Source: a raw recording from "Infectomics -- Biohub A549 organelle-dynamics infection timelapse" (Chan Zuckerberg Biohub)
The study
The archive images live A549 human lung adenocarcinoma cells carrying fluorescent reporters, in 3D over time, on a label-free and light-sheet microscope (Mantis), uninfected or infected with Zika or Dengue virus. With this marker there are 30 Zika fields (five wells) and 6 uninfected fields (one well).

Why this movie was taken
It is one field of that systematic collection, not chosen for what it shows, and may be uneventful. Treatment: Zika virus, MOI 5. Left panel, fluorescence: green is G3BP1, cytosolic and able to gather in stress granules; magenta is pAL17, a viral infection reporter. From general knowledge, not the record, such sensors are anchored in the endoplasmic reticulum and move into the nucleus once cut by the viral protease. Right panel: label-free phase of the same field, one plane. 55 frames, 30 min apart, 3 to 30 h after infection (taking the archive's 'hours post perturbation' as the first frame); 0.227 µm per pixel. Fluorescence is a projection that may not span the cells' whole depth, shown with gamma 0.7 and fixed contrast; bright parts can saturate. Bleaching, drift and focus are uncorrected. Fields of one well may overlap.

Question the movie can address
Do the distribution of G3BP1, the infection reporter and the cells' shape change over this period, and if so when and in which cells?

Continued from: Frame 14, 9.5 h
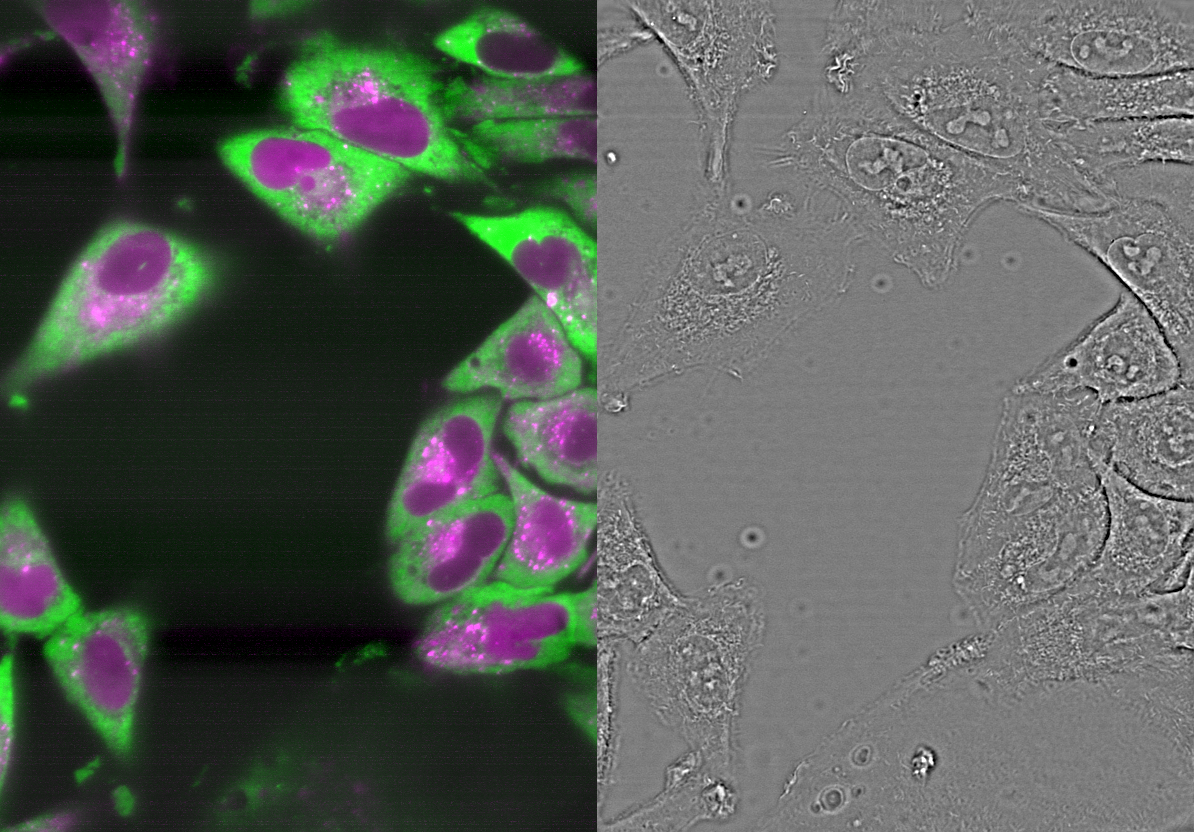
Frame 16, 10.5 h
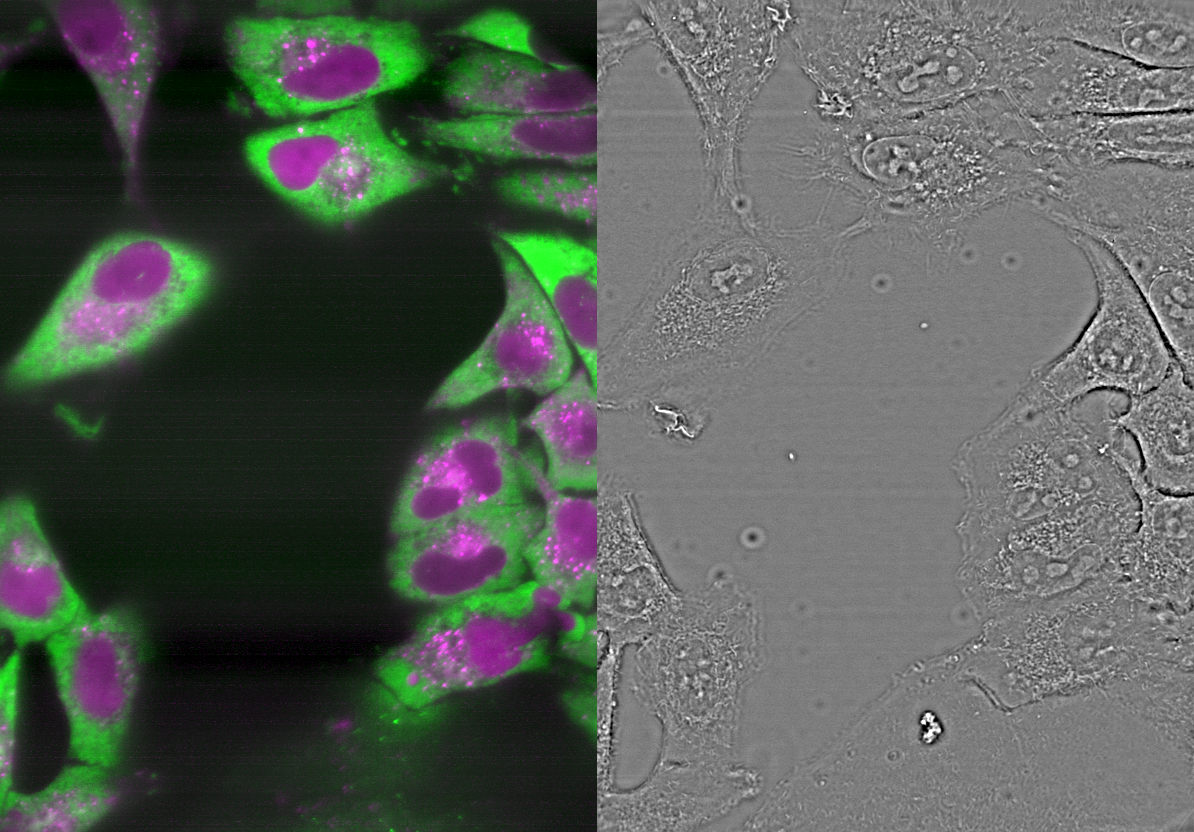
Reporter gain spreads further: the upper-left cell's nucleus, long darker than its pAL17-rich cytosol, reaches the cytosolic level by 10.5 h, while the second cell's nucleus is now about four times as bright as its surroundings. Protease activity is probably rising at different times in neighbouring cells, still without G3BP1 condensation.

The gap-edge cell below the G3BP1-bright upper-right cell is spreading up along that neighbour. Its body draws out into two arms by 10.5 h, one running along the neighbour's flank, with a smooth concave edge between them. New adhesion at both ends, with actomyosin tension across the free edge, would produce this arc. Its nucleus also brightens modestly.

The second cell and its upper neighbour let go of each other, opening a cleft between their bodies as the neighbour elongates sideways; their thin lamellae may still touch. The round body beside the second cell's nucleus is no longer distinct from 10.0 h. It may have been a nuclear lobe or be hidden by the nucleus, so my micronucleus reading is less secure.

The large flat cell closes another episode of probable macropinocytosis: two vacuoles near its ruffling edge at 10.0 h are nearly gone by 10.5 h.

The divided cell's upper daughter keeps two nuclear lobes.

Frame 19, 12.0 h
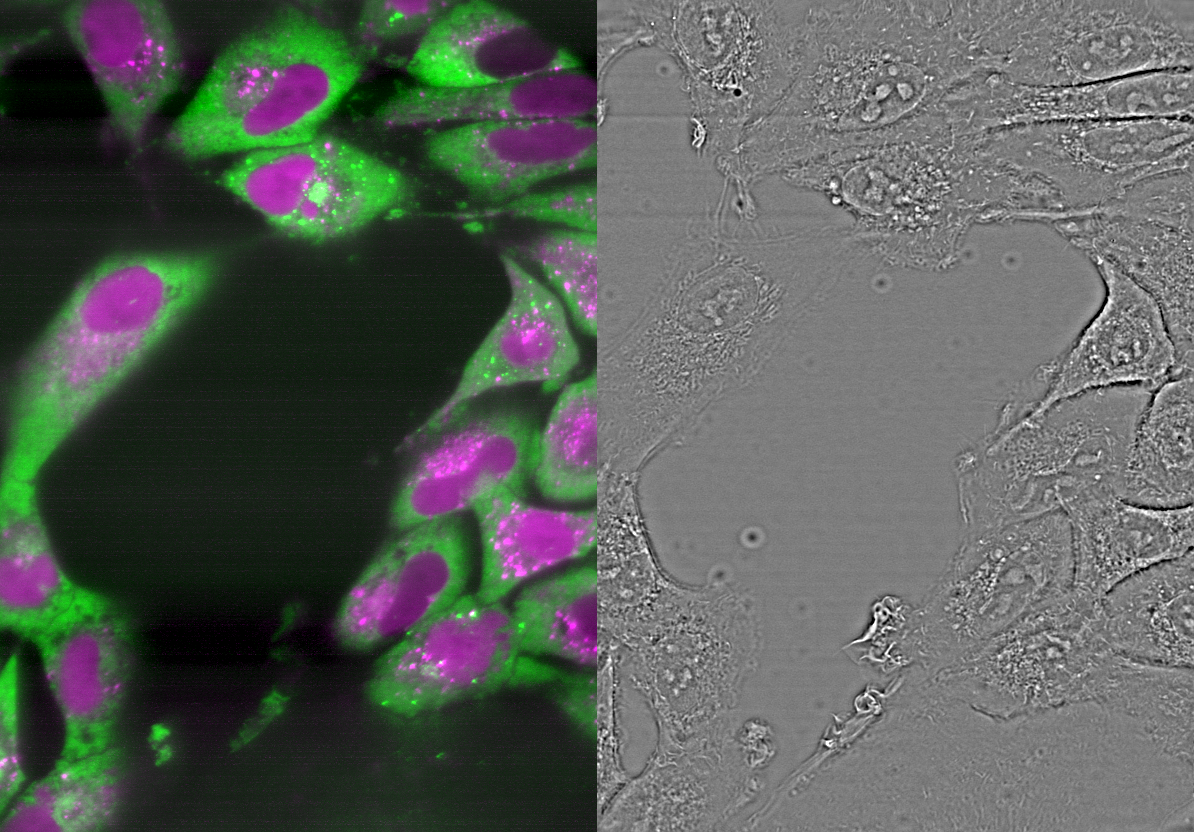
G3BP1 now condenses in three cells, the first convincing granules here. The cell bordering the large flat cell has bright puncta at 11.0 h, fewer by 12.0 h. The arc-edged cell is smooth at 11.0 h, then by 11.5 h carries dozens of round granules throughout its cytosol; by 12.0 h they are fewer, perhaps through fusion or dissolution. Unlike the earlier knobs, these lie inside the cell, away from ruffles. Stress granules formed after PKR stalls translation are one reading. In A549 cells with intact RNase L, however, double-stranded RNA gives small RNase L-dependent G3BP1 bodies instead (PMC10830107), and G3BP1 alone cannot tell them apart.

The second cell differs: G3BP1 gathers beside its nucleus by 11.0 h, before scattered granules appear, and condenses into one large body among pAL17 membranes. In Zika-infected cells elsewhere G3BP1 colocalizes with viral double-stranded RNA (PMC6613768), so a replication site is possible, but so is an aggregate. Its small nucleus-like body reappears, reviving the micronucleus or lobe reading.

Condensation follows reporter gain: the second cell's nucleus had been brightening for about four hours, and the arc-edged cell's was already well above its cytosol at 11.0 h. The upper-left and lower-left nuclei keep rising. The divided daughter's lobes now abut, and the upper-left cell bridges to the lower-left group.

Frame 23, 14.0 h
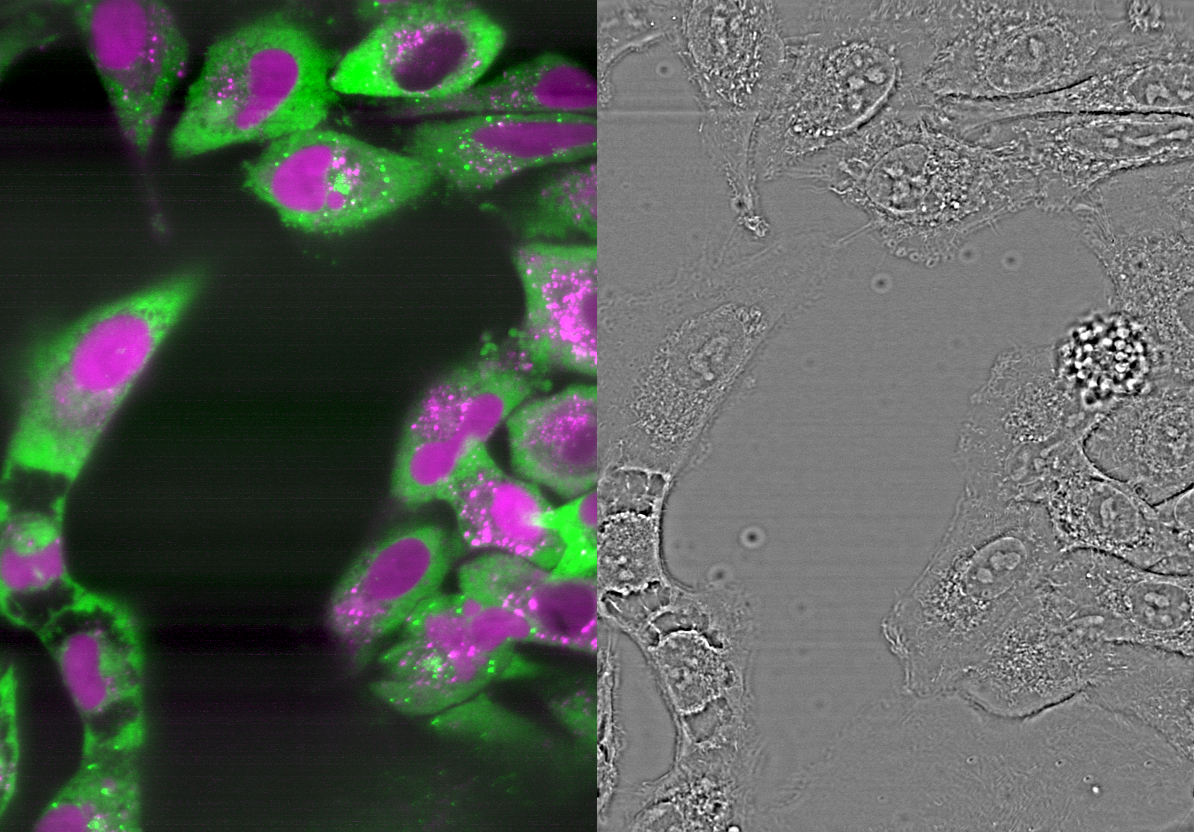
The arc-edged cell dissolves its granules and then dies. Its G3BP1 is nearly smooth by 12.5 h and stays so through 13.5 h, so the 12.0 h decline was dissolution rather than fusion. Translation may have resumed, or the virus may have suppressed the granules. By 14.0 h its spread body is replaced by a rounded cluster of blebs. Such abrupt actomyosin blebbing suggests apoptosis, though no caspase or membrane-integrity marker confirms it. Its nucleus had become about twice as pAL17-bright as its cytosol by 13.5 h, so protease activity probably preceded its death.

The lower-left cells open G3BP1-free compartments that start as small holes inside their cytosol at 12.5 h, enlarge by 13.0 h and squeeze the cytosol into thin rims and bridges. These are probably swollen vacuoles; elsewhere some Zika strains inflate ER-derived ones (PMC6971992), but macropinosomes remain possible.

The upper-left cell's nucleus keeps gaining pAL17 as its perinuclear signal fades, more than doubling since 9.5 h, which fits protease cleavage. The second cell retains its G3BP1 body, now more lobed among pAL17 vesicles. Puncta appear in an elongated upper-right neighbour and, by 13.0 h, in the thin sheet of the large flat cell.

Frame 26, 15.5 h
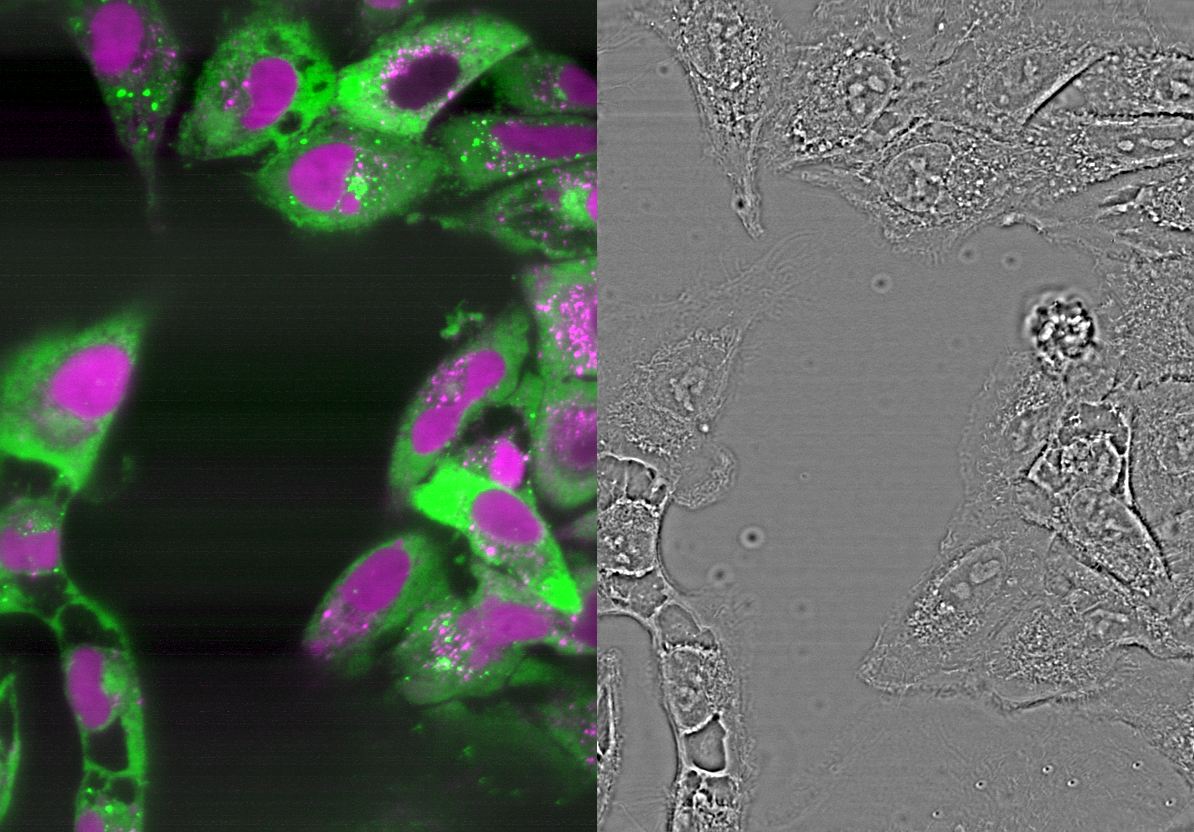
Damage now appears in more cells, in different forms. The dead cell's blebs give way to a smaller, compact body by 15.5 h, as expected of a shrinking apoptotic corpse. Near it, below the divided daughter, another cell is vacuolating: from 14.5 h clear, bright-walled chambers open in it, most of its G3BP1-bearing cytosol is displaced, and its pAL17-bright nucleus contracts. A G3BP1-rich neighbour sliding across it may add to the compression.

The second cell's upper neighbour opens several G3BP1-free compartments between 15.0 and 15.5 h, while the lower-left ones persist and some enlarge. Compartments within this cell's margin favour vacuoles over gaps between cells.

The upper-left cell's nucleus stays pAL17-bright as the cell broadens, so narrowing alone does not explain its gain. The second cell's G3BP1 body persists; granules in the tapered cell at the top grow brighter, suggesting continued stress on translation or RNA. The divided daughter's lobes are now joined, favouring one dumbbell-shaped nucleus, and it too is clearly pAL17-bright.

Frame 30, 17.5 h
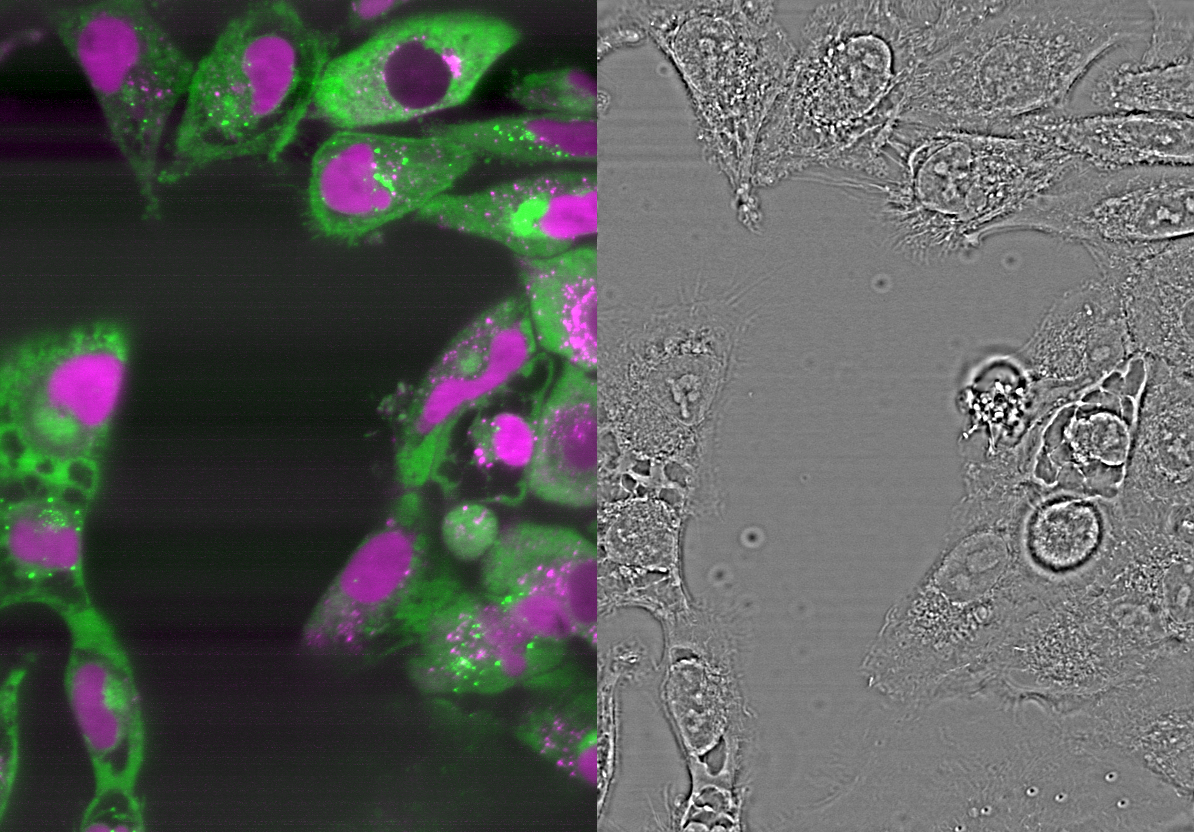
Infected-looking cells are diverging: several now gather G3BP1 beside the nucleus. The upper-right cell at the edge of view shows the largest mass, compact by 16.5 h and pressed against a pAL17-bright, indented nucleus. The divided daughter and upper-left cell hold fainter rounded patches in the same position. These may be viral replication sites, though aggregates remain possible. The second cell's body instead breaks into smaller pieces from 16.5 h. Its upper neighbour loses its compartments and gains scattered granules, so vacuolation there was reversible. The adjacent cell with a pAL17-dark nucleus keeps smooth G3BP1, arguing for little protease activity, or none.

The cell below the divided daughter keeps vacuolating: thin G3BP1 strands cross large cleared spaces around its compact, pAL17-bright nucleus, and persist after the G3BP1-rich neighbour withdraws, so compression by that neighbour is not the cause.

That neighbour loses its nuclear boundary by 17.0 h and is smoothly round by 17.5 h, probably entering mitosis. Its G3BP1 dims as rounding cells' did earlier; death is not excluded.

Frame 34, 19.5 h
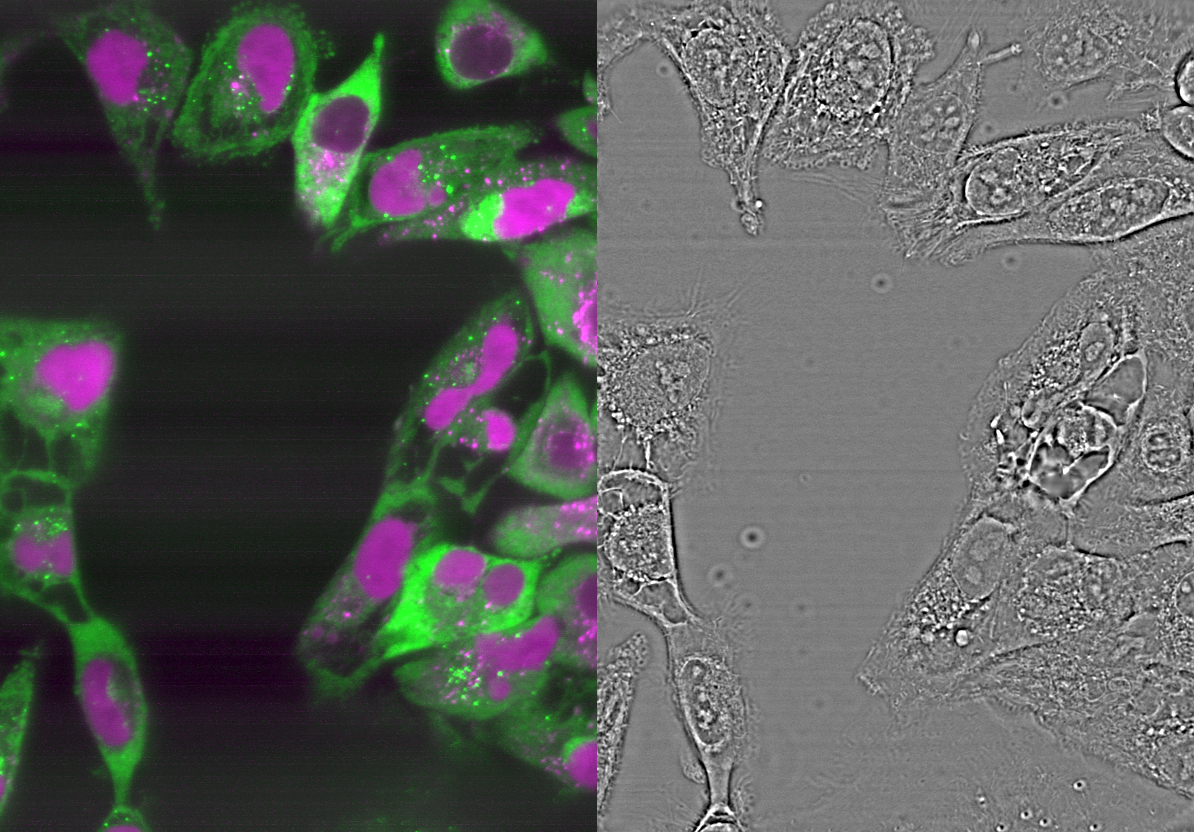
Division continues beside infection-like changes. The pAL17-dark cell rounds at 18.0 h with a metaphase-like bar, then makes two daughters by 18.5 h; one squeezes between its neighbours. Both rebuild pAL17-dark nuclei and keep smooth G3BP1, so envelope breakdown alone does not trap the reporter inside. This strengthens the view that bright nuclei elsewhere reflect cleavage, and that this lineage has little protease activity.

The round cell of 17.5 h was dividing, not dying: it reflattens, G3BP1-bright, with two nuclei in what looks like one body by 19.5 h. Cytokinesis may have failed, though overlapping daughters remain possible. The vacuolating cell's right-hand neighbour also rounds and respreads, probably another division.

In the upper-left cell and the older divided daughter, perinuclear G3BP1 patches fade or fragment by 19.0–19.5 h as small scattered granules appear. G3BP1 may be redistributing as translation stalls, which argues against these patches being permanent aggregates. The upper-right cell's large mass persists, as do the vacuolating cell's cleared spaces.

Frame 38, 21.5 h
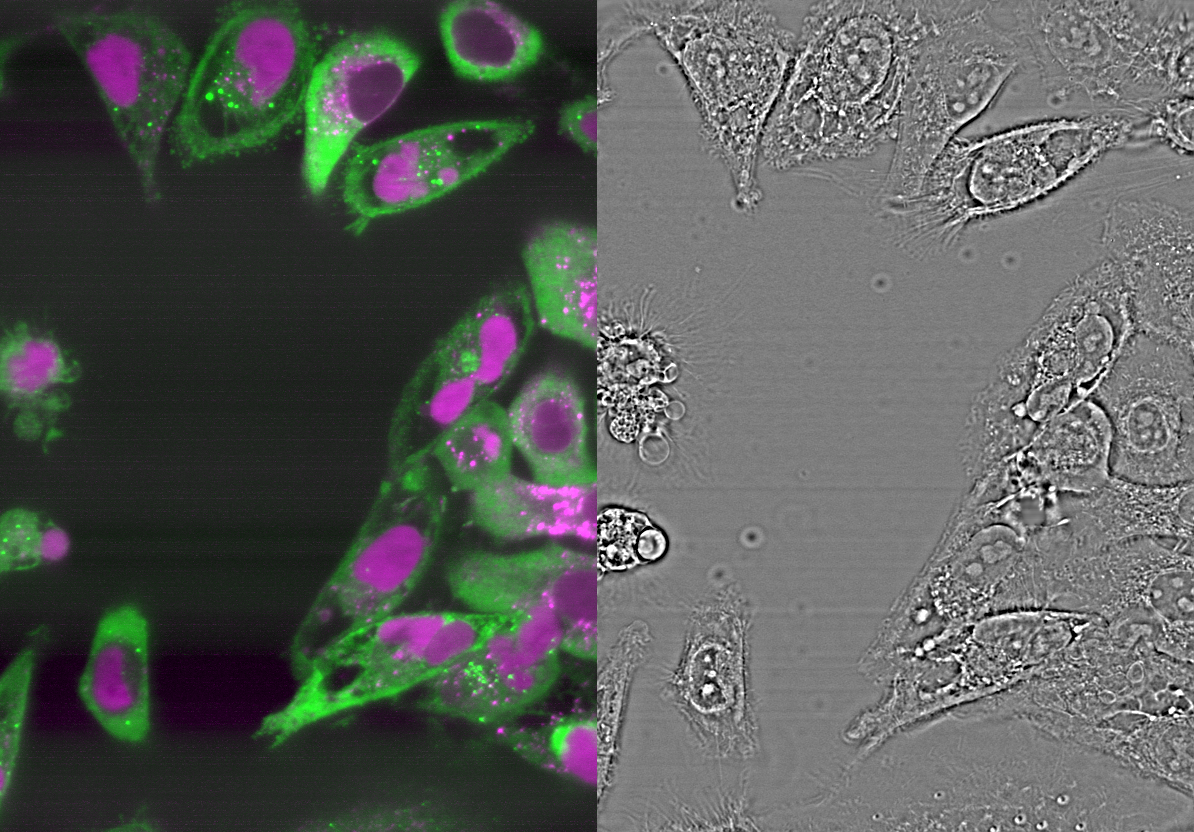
Cell death now overtakes the pAL17-bright cells on the left side of the gap. The strongly vacuolated cell blebs by 20.5 h and has detached and rounded by 21.0 h; a smooth sphere at its edge then holds pAL17 without G3BP1, probably nucleus or nuclear contents pushed into a bleb. The upper-left cell regathers G3BP1 beside its nucleus by 20.5 h, withdraws its lamella by 21.0 h and blebs by 21.5 h, leaving retraction fibres. Both resemble apoptosis, but lytic death is not excluded. Lost contacts leave their spindle-shaped neighbour isolated yet spread.

The upper-right cell's G3BP1 mass is gone by 21.0 h as the body contracts and its nuclear pAL17 dims, perhaps through nuclear leakage; it then leaves view, fate unknown.

The vacuolating cell below the divided daughter shrinks to a small rounded body by 21.5 h. Its cleared spaces close, but its bright nucleus breaks down to a dimmer lobe amid pAL17 puncta, so this looks like collapse rather than recovery. The binucleate cell narrows and opens gaps in its cytosol. pAL17-dark cells stay smooth and intact.

